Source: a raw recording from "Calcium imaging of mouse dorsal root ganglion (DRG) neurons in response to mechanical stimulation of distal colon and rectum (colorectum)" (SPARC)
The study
Mouse colorectum, spinal nerves and T12 to S1 dorsal root ganglia (DRGs) are kept alive ex vivo, still connected, at 32–34°C. The authors stimulate the colorectum mechanically and chemically and image DRG neurons to learn which respond and where they lie.

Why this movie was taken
It is one of many routine recordings, not chosen for its content, and may be uneventful. It shows the T13 DRG of mouse 20200910 (saline group; sex and age not given). The file name indicates graded colorectal distension (15 to 60 mmHg); "Lyr3" is probably a third focal layer. VGLUT2 sensory neurons express GCaMP6f (brighter when calcium rises); widefield. Only a small share of the neurons serve the colon. Left: fluorescence, reduced in size. Right: the same field, aligned, showing local rise over baseline relative to surroundings (black none, white 6%), lightly smoothed; it hides field-wide changes, and movement, focus shifts or debris can light it up. Rings or crescents are probably dust. 175 of 1225 frames are kept (one in 7), so brief events can be missed. Stimulus times, frame times and scale are unknown; complete recordings in the series last about 30 to 35 s.

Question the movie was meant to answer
Do any neurons in this ganglion change their calcium signal during colorectal distension, and if so, which and when?

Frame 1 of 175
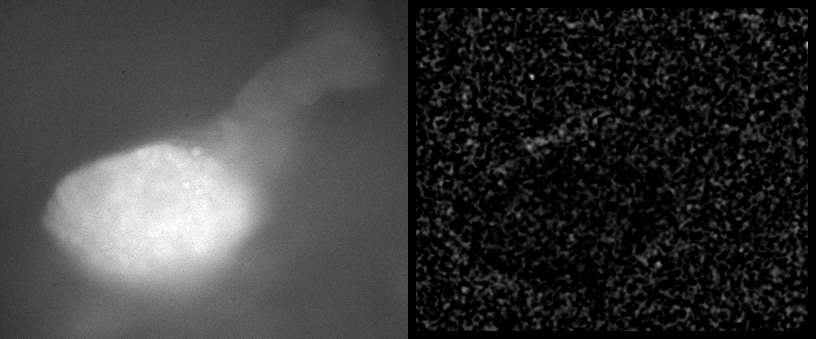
The T13 ganglion is a capsule packed with sensory neuron cell bodies, and it stays connected to the colorectum through its spinal nerve. Each neuron sends one axon branch to peripheral tissue and another to the spinal cord. Stretching the gut wall opens mechanically gated channels in colonic endings, probably including Piezo2 in some of them. If spikes reach the soma, voltage-gated calcium channels open and GCaMP6f brightens, typically rising within fractions of a second and fading over a second or more as calcium is cleared. Graded distension can therefore separate low-threshold afferents from those recruited only at noxious pressures. Since few neurons here should serve the colon, any response would probably be one or a few isolated somata.

For now the ganglion appears at rest. VGLUT2 neurons give it a strong overall glow, with a few rounded somata resolvable near the edge by the dimmer nerve or root, whose axons hold less indicator. Out-of-focus light merges most other cells, so steady brightness says little about firing. No soma-sized rise stands out within the ganglion; the weak streak along its margin follows the tissue edge, so slight movement explains it better than neuronal calcium.

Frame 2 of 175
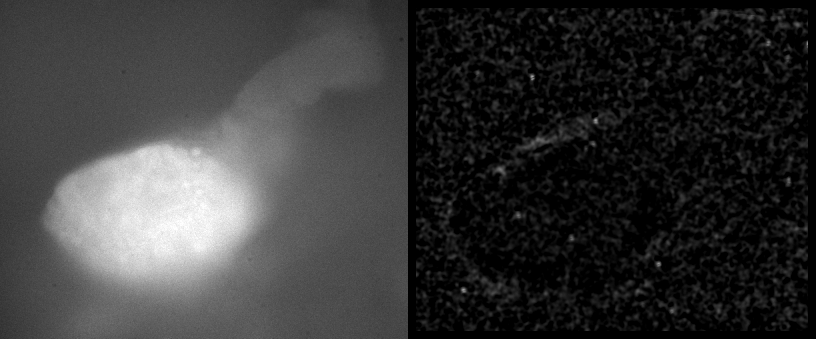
The ganglion's neurons still show no convincing response. The rise along its upper margin, toward the nerve junction, looks more continuous, and a fainter one shows along the opposite lower margin, but only because the background is less noisy than in the first frame; the tissue itself has not moved. A colonic afferent firing should fill one rounded soma with calcium, whereas these bands follow the tissue border across many cell widths. They probably mean that the ganglion sits here in a slightly different position or focus from the recording's baseline.

Within the ganglion only isolated specks appear, smaller than the resolvable somata, so they are not evidence of active neurons. The somata near the nerve junction keep their steady GCaMP6f glow. Either distension has not begun, or it has not driven detectable spiking in the cells in focus here. Weak calcium rises in deeper neurons could also be lost in the glow of their neighbours.

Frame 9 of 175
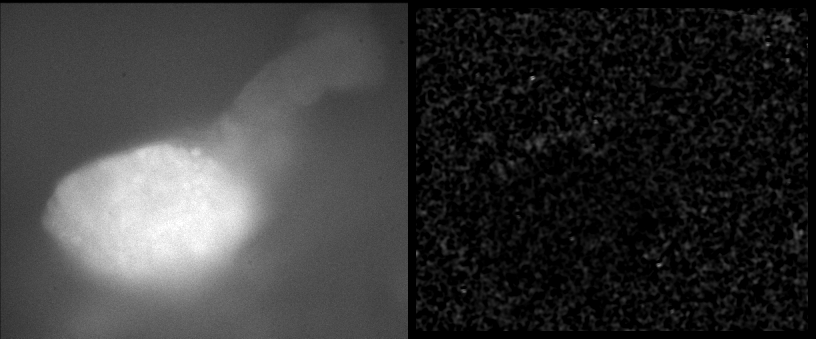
The ganglion is being pulled away from its starting position, and no neuron shows a detectable calcium response. It lay still until about frame 7; a blank strip then opened at the field edge as the images were realigned to follow the moving tissue. The upper-margin band weakened quickly to faint patches at that moment, and the fainter signal on the opposite margin faded with it. Calcium clearing from active neurons would leave fading cell-shaped signals, not a border lost along its whole length.

Two other recordings of this ganglion, at other focal depths, shift at the same frames, which points to a timed stimulus rather than chance drift. In related work by optical recording, the colorectum is inflated by computer-controlled steps of 15, 30, 45 and 60 mmHg (PMC6513768). This is therefore probably the first, gentle distension tugging the ganglion through its nerve, although the movie does not report pressure. The resolvable VGLUT2 somata near the nerve junction keep their steady GCaMP6f glow.

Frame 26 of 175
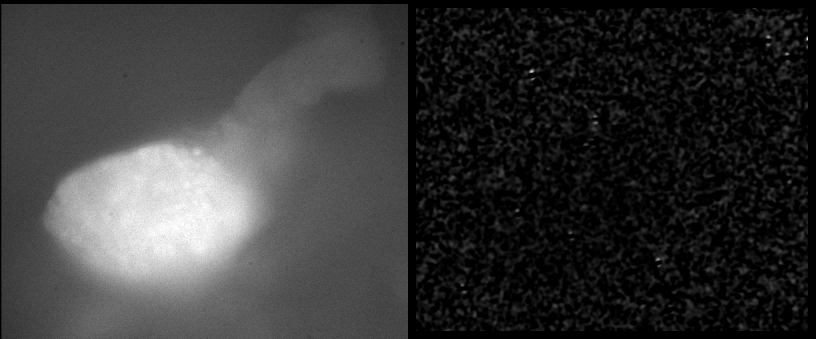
The ganglion is held away from its starting position, by about 3% of its shorter diameter, and its neurons stay quiet. Such a sustained hold suits the first distension step, which would be about 15 mmHg, a pressure that low-threshold but not high-threshold colonic afferents should detect. Neither kind shows a soma-sized calcium rise. The band along the upper margin has sunk toward the background. A faint patch at the margin away from the nerve junction comes and goes without a sharp onset, so it is probably displaced edge, although a weakly active neuron cannot be fully excluded.

The bright specks now often form pairs, both inside the ganglion and in the cell-free area beside it. Neurons could not produce this shared pattern; marks fixed in the optics, displaced when the moving tissue was realigned, would. The resolvable VGLUT2 somata near the nerve junction keep a steady GCaMP6f glow, so any distension so far has evoked too little somatic calcium to detect in this layer.

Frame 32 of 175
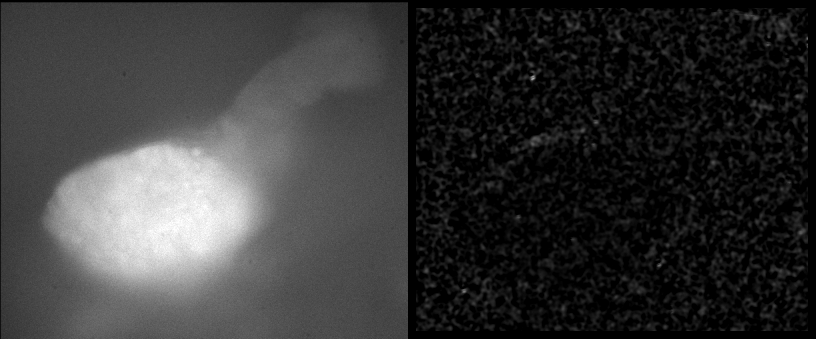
The ganglion is sliding back toward its starting position, probably because the first distension has been released, and none of its neurons shows a convincing calcium response. The tissue was held for about 23 kept frames, then the strip narrowed in the last frame. The upper margin stayed quiet for most of the interval. A faint patch then appeared midway along it and lengthened within a kept frame or two into a streak toward the nerve junction. Firing in one colonic afferent could explain a fast rise, but it should fill a rounded soma, whereas this signal again follows the border across several cell widths.

The paired specks moved closer together as the streak formed, including the pair outside the ganglion, so tissue and alignment changed at the same moment. The streak lies where the band lay at the start, as expected if the ganglion is regaining that position. The resolvable VGLUT2 somata near the junction keep their steady GCaMP6f glow, with no off-response to the release.

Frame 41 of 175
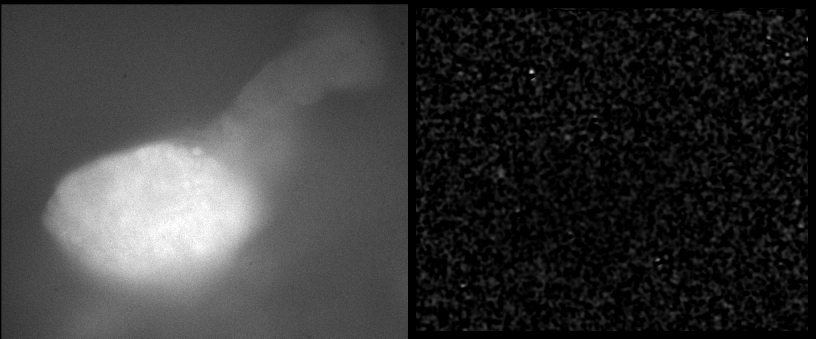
The ganglion finished returning to its starting position, rested there briefly, and was then pulled away again, farther than before. The border signal lengthened along the upper margin toward the nerve junction and held steady while the tissue was back, then vanished within about two kept frames as the new pull began. While it lasted, a similar rise ran along the nerve's far edge, which holds axons rather than cell bodies, and a fainter one flickered at the opposite lower margin. One colonic afferent could not light all three together, whereas a shift or tilt of the whole tissue could.

This second pull begins about 32 kept frames after the first and is larger, as a stepped series of rising pressures should be; 30 mmHg would come next. Both other recordings of this ganglion shift in the same way at the same frame. A faint patch remains at the margin away from the nerve, where an earlier remnant lay; it is too weak to call a responding neuron.

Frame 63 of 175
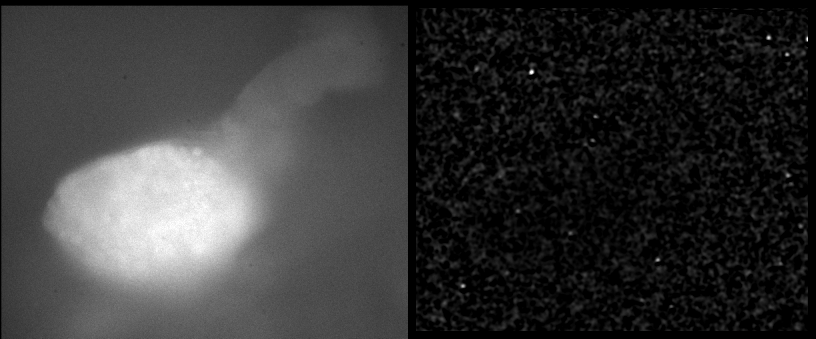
The ganglion is held in its second, larger displacement, and its neurons stay quiet. It creeps slightly farther from its starting position during the hold, by roughly a quarter, as stretched soft tissue does. If this is the 30 mmHg step, it exceeds the 20 mmHg or so taken as noxious for mouse colorectum (PMC6513768), so both low- and high-threshold colonic afferents could now be recruited. No isolated, soma-sized calcium rise appears here, and the bands along the ganglion and nerve borders do not return.

The faint patch at the margin away from the nerve fluctuates and at times spreads into a streak along the border. It is present while the tissue is displaced and follows the edge, so displaced margin explains it better than firing. Several specks have become sharp and mostly single, including those outside the ganglion. The resolvable VGLUT2 somata near the nerve junction show no clear change in GCaMP6f signal, although brief, weak or deep responses could still escape detection.

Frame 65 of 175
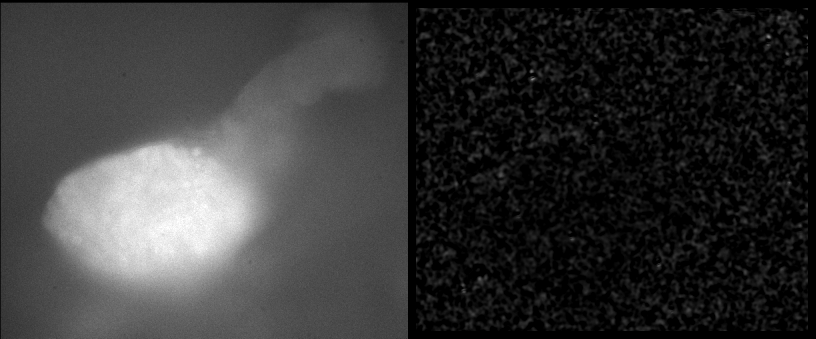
The second pull is released between the last two kept frames, and no neuron in this layer shows a convincing calcium rise. The sharp specks dimmed and split together, both over the ganglion and beyond it, while the blank strip at the field edge narrowed by nearly half. That shared timing means the whole tissue moved back toward its starting position. The hold lasted about 24 kept frames, much like the first, which suits timed distension steps. A trace of the upper-margin band is already reappearing, as it did after the first release.

The faint patch at the margin away from the nerve persists near noise level, without the fast rise expected of a spiking afferent. Another weak patch appears just outside the lower margin in the last frame only; its position and single-frame appearance argue against a neuron. The resolvable VGLUT2 somata near the nerve junction keep their GCaMP6f glow.

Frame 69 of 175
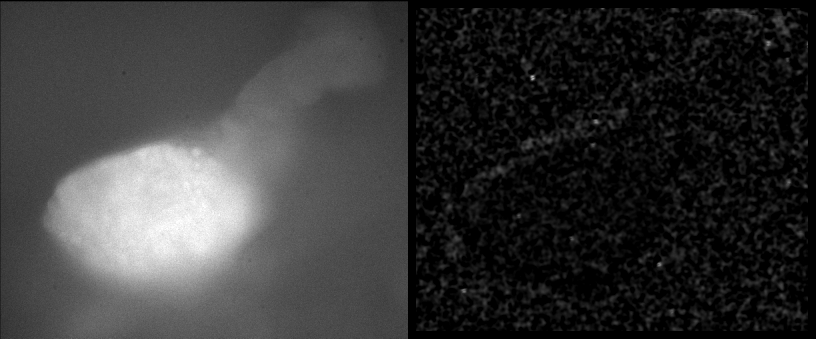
The ganglion and its nerve are coming to rest again near their starting position, between two pulls, and no neuron gives a convincing calcium rise. The upper-margin signal returned within one kept frame as two separate segments, then lengthened more slowly into a nearly continuous band toward the nerve junction, with fainter signal around the ganglion's far end and along the distal nerve edge. A compact patch midway along the margin briefly resembled a cell, but it merged into the band instead of staying a discrete soma and fading as a calcium transient would.

The tissue stops slightly short of where it began, by about 1% of the ganglion's shorter diameter, perhaps because stretched tissue recovers slowly. The specks stayed nearly fixed while the band spread, so sideways shift alone probably does not explain it; slow tilt, stretch or focus change may add to it. The resolvable VGLUT2 somata near the junction show no matching GCaMP6f rise.

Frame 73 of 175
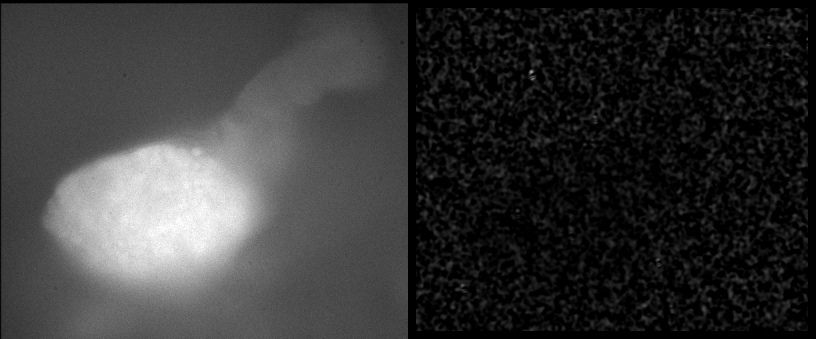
The ganglion and nerve are starting a third pull away from their starting position, and no neuron shows a raised calcium signal. The upper-margin band and the distal nerve-edge signal weakened slightly over three kept frames, then vanished together in the last one. The specks split and the blank strip at the field edge widened at that same moment. Calcium pumps and exchangers would probably clear firing neurons at differing rates, leaving some somata fading; nothing cell-shaped remains, and the resolvable VGLUT2 somata near the nerve junction keep their GCaMP6f glow.

The three pulls began about 32 to 33 kept frames apart, and the first two were each held for 23 or 24. If the holds are 5 s distension steps, as in related recordings (PMC6513768), one kept frame is about 0.2 s. Such regular onsets and holds fit the stated pressure series better than spontaneous gut contraction, particularly as that study kept nifedipine in the bath, which relaxes gut muscle.

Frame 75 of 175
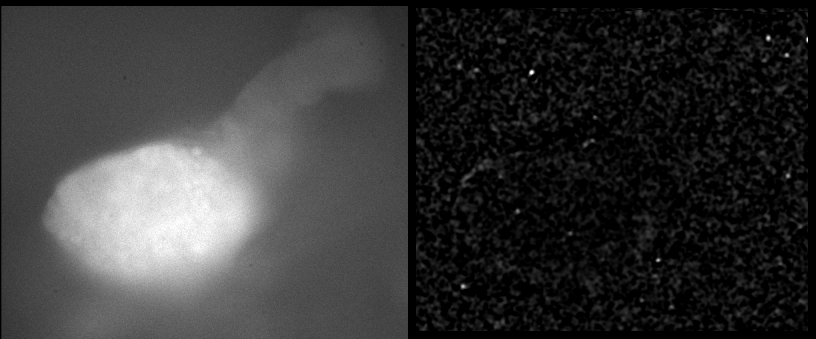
The ganglion completes its third pull, ending farther from its starting position than in either earlier one, and no neuron in this layer shows a convincing calcium rise. In the first new frame the specks, including those beyond the tissue, became single and sharp together, and the blank strip at the field edge widened further; both then held. The whole move took about two kept frames, as expected if a valve opens onto a higher pressure, which would now be about 45 mmHg.

The faint patch at the margin away from the nerve returned with this step and then lengthened along the border. A similar streak appeared there during the second pull. Its recurrence in a displaced position favours tissue edge over a colonic afferent, which should fill one rounded soma. A weak, diffuse rise at the end nearer the nerve is broader than a soma and barely above noise. The resolvable VGLUT2 somata near the junction keep their GCaMP6f glow, so distension-evoked firing remains undetected.

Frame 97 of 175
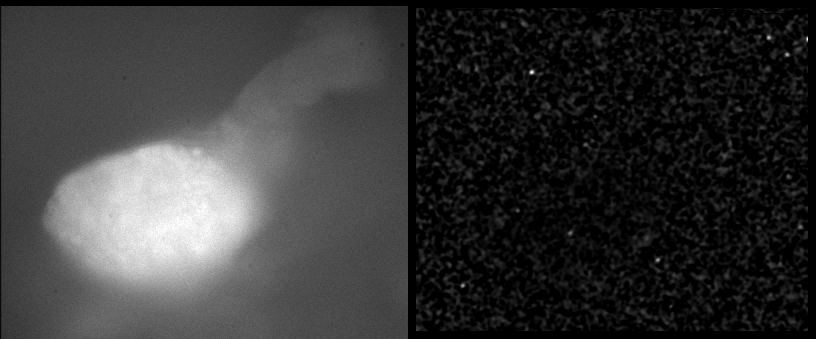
The ganglion is held in its third displacement, about 5% of its shorter diameter from where it began, and its neurons show no convincing calcium rise. If this is the 45 mmHg step, it is the strongest stimulus so far and well into the noxious range. A colonic afferent recruited by it should brighten one rounded soma and stay raised or decay smoothly while its neighbours stay dark. The specks stay single and nearly fixed, dimming slightly only at the end, so the tissue was steady for most of this time.

The faint streak at the margin away from the nerve and the diffuse rise at the end nearer the nerve fluctuate without growing, with a weak arc along the lower border. They weaken together in the last frame as the tissue starts to relax. Weak signal on opposite borders fits slight stretch, focus or tilt better than firing. The resolvable VGLUT2 somata keep their GCaMP6f glow. Responses that are weak, brief or deep could still be missed.

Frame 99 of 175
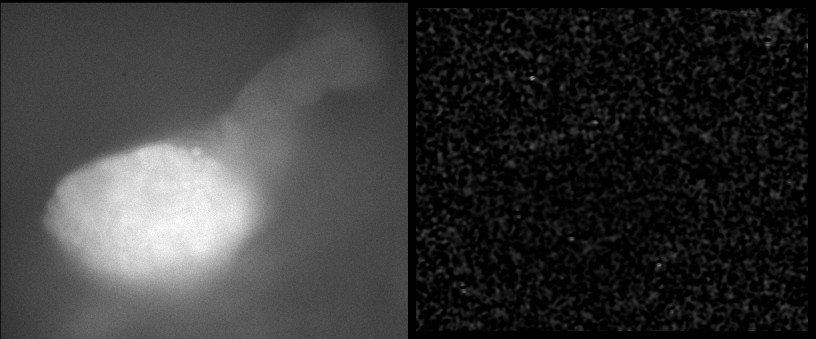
The ganglion and its nerve are sliding back toward their starting position, ending a third hold of about 24 kept frames. The specks split together, both over the ganglion and beyond it, then became more nearly single in new positions by the next kept frame, while the blank strip at the field edge narrowed by half. The diffuse rise at the end nearer the nerve disappeared with this step, so it probably came from tissue position rather than a slowly clearing afferent. A faint patch at the distal nerve, where there are axons and no somata, is barely above noise.

Inside the ganglion, away from the nerve, one faint patch about the size of a soma shows as the tissue moves. It is close to noise, and a distension response should start with a pull rather than at its release, so it is not yet evidence of a responding neuron. The resolvable VGLUT2 somata near the junction keep their GCaMP6f glow.

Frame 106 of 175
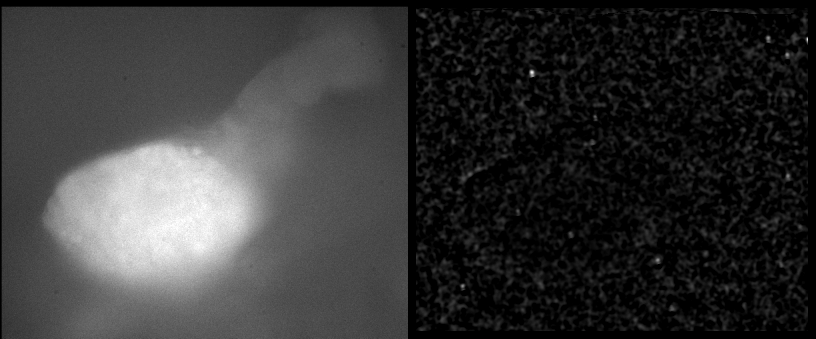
The ganglion rested near its starting position, then was pulled away a fourth time in a single kept frame, farther than ever. The border band returned midway along the upper margin while the tissue was back, strengthened over several kept frames, weakened abruptly and then vanished as the specks moved together and the blank strip widened. It was fainter and shorter than before. A streak then appeared at the margin away from the nerve, as in the earlier pulls. This onset comes about 32 kept frames after the third, so the sequence now matches four rising distension steps, with 60 mmHg last.

Inside the ganglion, away from the nerve, one faint, roughly soma-sized patch stands out from about frame 102, before the pull, and is weaker but still present after it. It is only about 0.7% brighter relative to its surroundings. A weak calcium rise in one neuron is possible, but it began during the rest rather than with distension and lacks a clear rise and decay, so I cannot call it a responder.

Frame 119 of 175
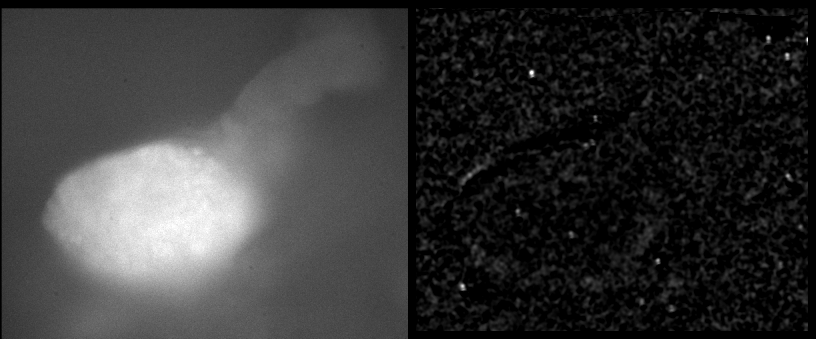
The ganglion is held in its fourth and largest displacement, about 6% of its shorter diameter, probably the 60 mmHg step, and no neuron brightens clearly with it. Along the upper margin toward the nerve, where the earlier band brightened, even the background flicker has dropped out, leaving a narrow empty strip. It formed within the first few kept frames and then held. A tissue edge lying on the opposite side of its baseline position would probably produce this; afferent firing would not. The streak at the margin away from the nerve and the diffuse rise at the end nearer the nerve, with a weak arc along the lower border, are stronger than in the third hold, as a larger displacement predicts.

The faint soma-sized patch inside the ganglion stays raised until about frame 117, then fades. Because it was present both before and during this pull, simple displacement explains it poorly. At well under 1% and out of step with the stimulus, it remains a weak candidate for neuronal calcium, not a distension response.

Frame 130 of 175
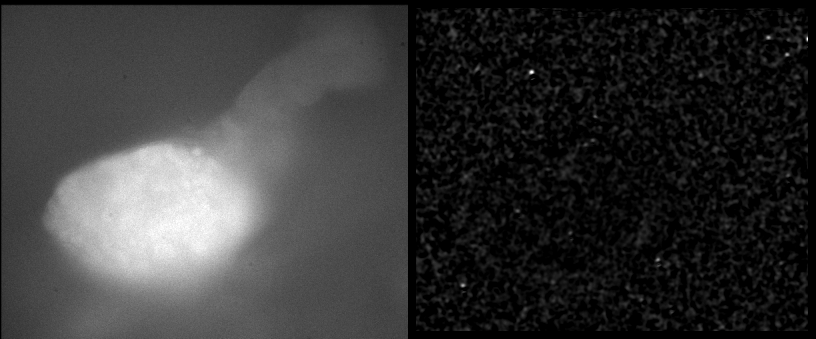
The ganglion held its largest displacement for most of this interval, then began to return in the last kept frame, and no neuron shows a convincing calcium rise. The empty strip and adjoining streak along the upper margin, and the diffuse rise at the end nearer the nerve, fluctuated without growing and then disappeared together. The specks dimmed at the same moment, including those beyond the tissue, and the blank strip at the field edge narrowed. Calcium clearance in separate neurons could not do all this at once, so the whole tissue probably started back toward its starting position.

This fourth hold lasted about 24 kept frames, like the earlier ones, so the release probably ends the 60 mmHg step. High-threshold colonic afferents should have been driven most strongly here, and no soma in this layer became persistently bright. The faint patch inside the ganglion flickers once near frame 121 and is then lost in noise. The resolvable VGLUT2 somata near the junction show no matching GCaMP6f rise.

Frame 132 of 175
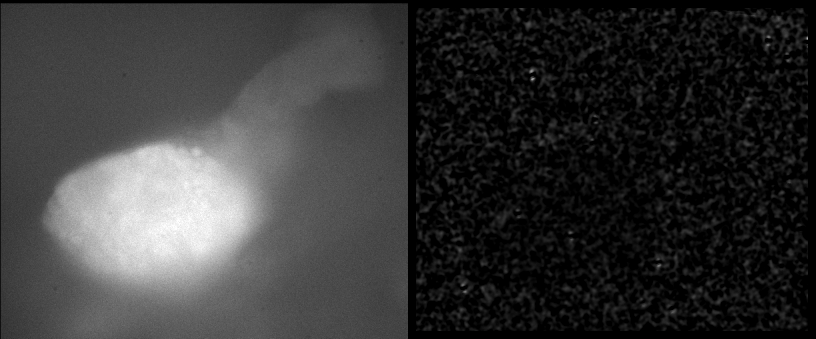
The ganglion keeps relaxing toward its starting position after the fourth pull, and no neuron in this layer shows a convincing calcium rise. The specks go from mostly single to clearly paired over two kept frames, inside and outside the tissue, while the blank strip at the field edge narrows further. The tissue is therefore sliding back progressively rather than in one jump, as stretched tissue often does when its load is removed. Border bands have not clearly returned yet, as expected at a position partway back.

Inside the ganglion, away from the nerve, the faint soma-sized patch is visible again, within about half a soma's width of where it lay before and during the fourth pull. Its recurrence at one spot argues against random noise, but it has now appeared during rest, pull and release. A colonic afferent driven by gut stretch should follow the stimulus more closely. Weak irregular calcium activity, or slow change in tissue texture, would both fit. A discrete rise and smooth decay once the tissue settles would favour a neuron.

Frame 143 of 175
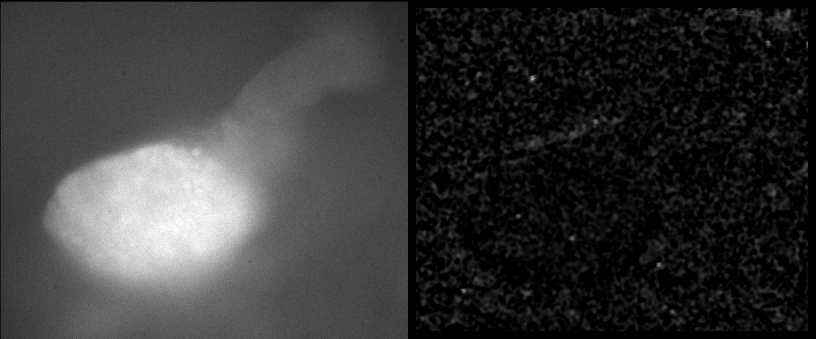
The ganglion settles slowly toward its starting position after the last pull, and its neurons show no convincing calcium rise. The border signal reappears along the upper margin within a kept frame or two, becomes clearer over the next several and is still present, with a faint companion at the distal nerve edge, where there are axons rather than somata. The same band marked the tissue's starting position and each earlier rest, so its return means relaxation rather than a new pull. The recovery takes about ten kept frames, slower than after the earlier pulls, as tissue stretched furthest might show. No fifth pull comes, although the earlier spacing would have placed one by now, which fits a series of just four pressures.

The faint soma-sized patch inside the ganglion is lost within the first few kept frames, without the rise and smooth decay expected of an afferent. A weak patch at the lower margin on the nerve side appears near the end and is too brief to call a neuron.

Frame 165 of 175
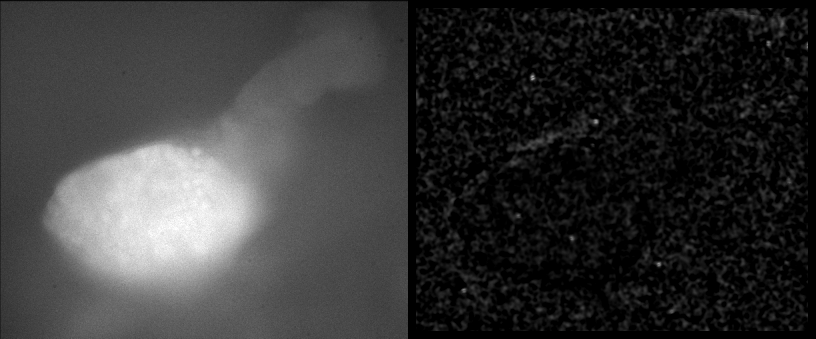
The ganglion rests near its starting position, and none of its neurons shows a convincing calcium rise. The upper-margin band persists throughout, varying in strength and extent without spreading into a soma, just as it did before the first pull. Faint signal at the distal nerve edge comes and goes, as does a weak trace around the ganglion's far end. The specks hold nearly fixed positions, so the tissue is steady, though still about 1% of its shorter diameter from where it began; incomplete elastic recovery or slow drift could explain that remainder.

The four pulls have probably ended with the last distension, and this is the recovery period. Colonic afferents that had fired strongly could leave a slowly fading soma here, and sensitised ones could keep firing without a stimulus; neither appears. The weak patch at the lower margin vanished within a few kept frames, so it gains no support as a neuron.

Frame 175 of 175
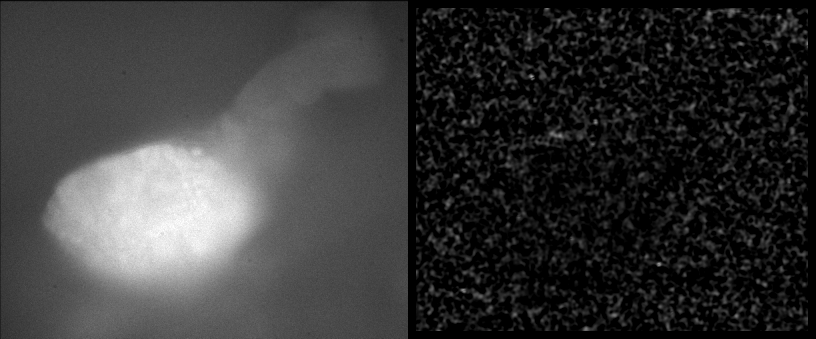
The ganglion stays near its starting position to the end of the recording, and none of its neurons shows a convincing calcium rise. The upper-margin band weakens slightly, then narrows and regains contrast in frames 172 and 173, with faint traces toward the ganglion's far end and along the distal nerve edge. Ganglion and axon-filled nerve changing together again fits a small change in position or focus. In the last frame the band breaks into a short patch on the margin. This could look like a firing soma, but background noise rises across the whole field, perhaps from less averaging at the recording's end, so no calcium activity can be claimed.

Overall, this layer shows four growing pulls on the ganglion, probably the four distension pressures, but no neuron that brightened in step with them. T13 may contain few colonic afferents, or their responses may have been weak, brief or deep. One faint patch inside the ganglion is too small and too poorly timed to count as a responder. The result cannot show that these neurons are insensitive to distension.

